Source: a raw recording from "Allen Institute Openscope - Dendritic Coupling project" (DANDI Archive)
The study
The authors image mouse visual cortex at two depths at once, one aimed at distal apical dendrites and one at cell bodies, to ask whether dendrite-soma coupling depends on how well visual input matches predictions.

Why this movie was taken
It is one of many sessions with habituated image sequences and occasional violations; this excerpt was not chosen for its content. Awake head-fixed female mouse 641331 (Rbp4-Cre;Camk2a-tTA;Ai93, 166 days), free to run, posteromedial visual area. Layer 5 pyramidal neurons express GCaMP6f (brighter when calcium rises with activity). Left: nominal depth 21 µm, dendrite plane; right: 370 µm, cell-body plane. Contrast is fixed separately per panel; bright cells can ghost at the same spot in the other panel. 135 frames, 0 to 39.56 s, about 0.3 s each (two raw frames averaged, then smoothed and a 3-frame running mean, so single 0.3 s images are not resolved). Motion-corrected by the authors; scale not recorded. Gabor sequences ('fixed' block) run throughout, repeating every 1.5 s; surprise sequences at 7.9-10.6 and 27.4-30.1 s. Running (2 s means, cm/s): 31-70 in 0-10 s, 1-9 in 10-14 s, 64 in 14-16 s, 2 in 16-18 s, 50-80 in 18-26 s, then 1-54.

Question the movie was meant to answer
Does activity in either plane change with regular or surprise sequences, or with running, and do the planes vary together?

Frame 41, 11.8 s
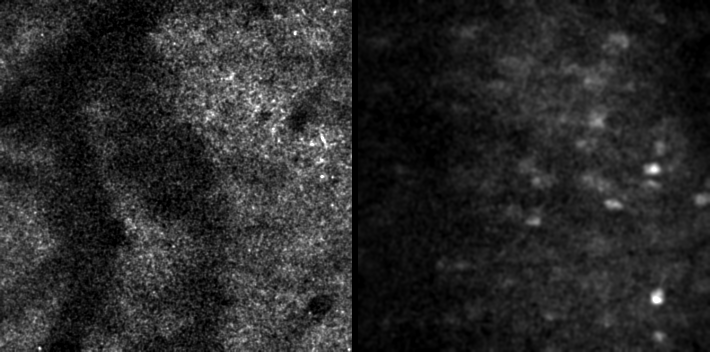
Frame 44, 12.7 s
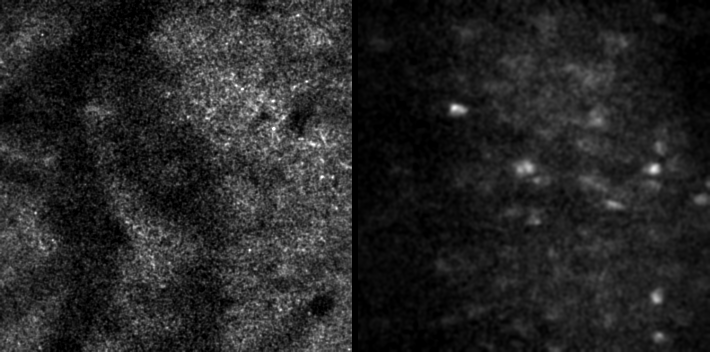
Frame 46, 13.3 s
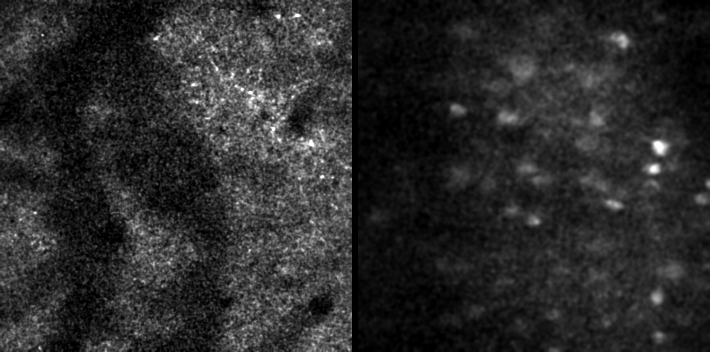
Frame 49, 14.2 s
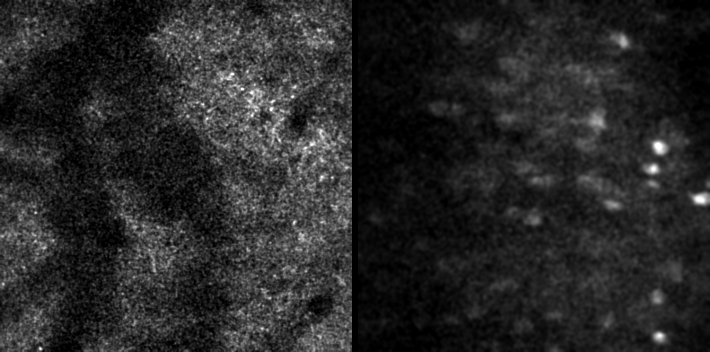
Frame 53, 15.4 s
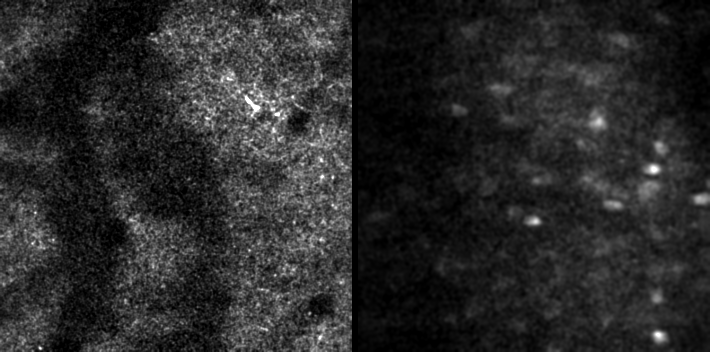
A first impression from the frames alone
One tuft dendrite and one pale soma rise together in all five dendrite events, dendrite first. Frames and notes: the segment lights near 9.2, 15.2, 22.7, 25.7 and 30.1 s, and the pale soma follows each time by about 0.2-0.3 s. The two lie at different positions, so ghosting does not explain it, and other tuft branches do not follow. Established: in V1 almost all layer 5 tuft events are also seen in the soma [PMC6974354], and thin dendrites can report calcium sooner than somata. Inference: this is probably one neuron seen at both depths, with shared input to two cells as the main alternative. The lead does not show a dendritic origin. The fixed recurrence covers both regular and surprise sequences.

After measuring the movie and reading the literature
Surface dendrite and deep cell light up together
In one 40 s clip from an awake mouse's visual cortex, a few dendrite branches near the brain surface and one blurry cell body far below brightened together five times out of five, probably because they belong to one nerve cell (not traced), and the dendrite's slight head start is what faster dendritic calcium signals would give.

Missing tests first: no z-stack, no full session and no unsmoothed frames are available here, so neither the anatomy nor a true lag can be tested.

Layer 5 pyramidal neurons send an apical dendrite to the surface, where it spreads into a tuft. Calcium often rises in tuft and soma together. Are a tuft segment and a pale soma, imaged in two planes at once, such a pair?

The co-occurrence is real. In this 40 s clip, 5 of 5 segment events have a soma rise and the reverse; at a looser threshold the soma has one extra small rise. Correlation is 0.79; shifting by any amount, or by whole stimulus cycles, gives at most 0.33. Dropping any event, or using non-overlapping averaged frames, keeps it at 0.72-0.81, so averaging did not create it. Outside the events nothing links the two. Ghosts here sit at identical coordinates; this pair is far apart.

Details change. Other tuft pieces join. Another soma joins four of the five events. All five rises fall at one phase of the sequence, near the fourth image, in fast-running cycles.

That makes shared drive serious. Two different somata, the pale one and another, reach 0.73 with each other, and in the stricter map test four other somata pass equally. In favour of one neuron, no other soma exceeds 0.47 with the segment, and the pair agrees on which 5 of 14 fast cycles to respond in (chance 5e-4). I put one neuron at about 70%, as inference.

The dendrite leads by 0.20-0.33 s in 5 of 5 events. A 0.4 s decay applied to the dendrite trace removes the lag and improves the match (tau fitted on the same data), and the nearest paper states that somatic calcium is slower. No dendritic origin is implied. Across the other movies lags have both signs.

Repeats: the same pair in 0 of 2 other movies of the mouse (identity uncertain). The same kind is clear in 1 of 5 movies opened, a tuft and another soma with 3 of 3 onsets, r 0.86 against a null of 0.31. The other four are not decisive.

The record holds no result and I found no paper of this dandiset. PMC6974354 already establishes high soma-tuft coupling in V1. What is left is an untraced PM example. Next: full-session lone-event counts, regular against surprise.

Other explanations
1) Two neurons sharing visual drive and running gain: about 27%. For: rises locked to one sequence phase; all five fall in fast cycles (running bins 54-77, 5 of 14 with running of at least 44 cm/s; the fifth lies at a 13/54 bin boundary); soma (98,109) joins four of five; two separate somata, the pale one and (176,221), correlate at 0.71-0.73 at best lag, so different cells can come close to 0.79. Against: the pair skips the same 21 of 26 cycles, including 9 fast ones; (176,221) itself reaches only 0.47-0.49 with the segment. 
2) Crosstalk: about 1%. Real ghosts lie at identical coordinates; this pair is about 96 display pixels apart and the right panel at the segment's position gives r 0.24. 
3) Motion, focus, global brightness: about 1%. Controls do not follow. 
4) Same neuron with dendrite-initiated events: not excluded, not supported, since slow somatic kinetics suffice. 
Processing: the 3-frame mean and shrinking cannot create the 5/5 match (independent frames keep 0.72-0.76) but blur the lag. A 40 s excerpt could by luck show 5/5 for a looser pair.

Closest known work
Nearest opened: PMC6974354. Same: awake mouse visual cortex, layer 5, tuft-wide transients, high coupling along the neuron (trunk-tuft r 0.92, soma-trunk 0.74), few distal-only events, slower somatic kinetics stated, coupling unchanged by vision and running. Differs: V1, reconstructed neurons, GCaMP6s, planes 170 um apart imaged semi-simultaneously, gratings or darkness; soma-to-tuft estimated from steps or imaged non-simultaneously. It estimates that about 40% of somatic events miss the distal tuft; here 0 of 5 do, too few to contradict. Left as new: only an untraced PM example, in both planes at once, during Gabor sequences. 
PMC10860604 (opened, passages): related Gabor paradigm in V1, compartments not matched by cell. 
PMC13537764 (opened, passages): frontal tufts time-locked to a cue, somata more variable; ROIs of populations, not this pairing. 
PMC10192216: abstract only, not opened. Beaulieu-Laroche 2019: cited inside PMC6974354, not opened.

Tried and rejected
Crosstalk, brightness and neighbour leakage (5, 8). Shift null (8), cycle-shift null, leave-one-event-out, all-soma ranking and independent frames (30). Per-soma map null (16): passed, but not uniquely. Six-movie pair scan (21): not selective in the other movies except rec_15984314. Cycle table in a check printed 6 and 7 hits because the 15 s event spills into the next window; onset counting gives 5 of 26 (30). Amplitude match over five events: too few (11). Cross-day registration: planes shift differently (12); same pair not recovered (26, 31). Kinetic filter (26). Not run: z-stack, full session, raw-frame lag.

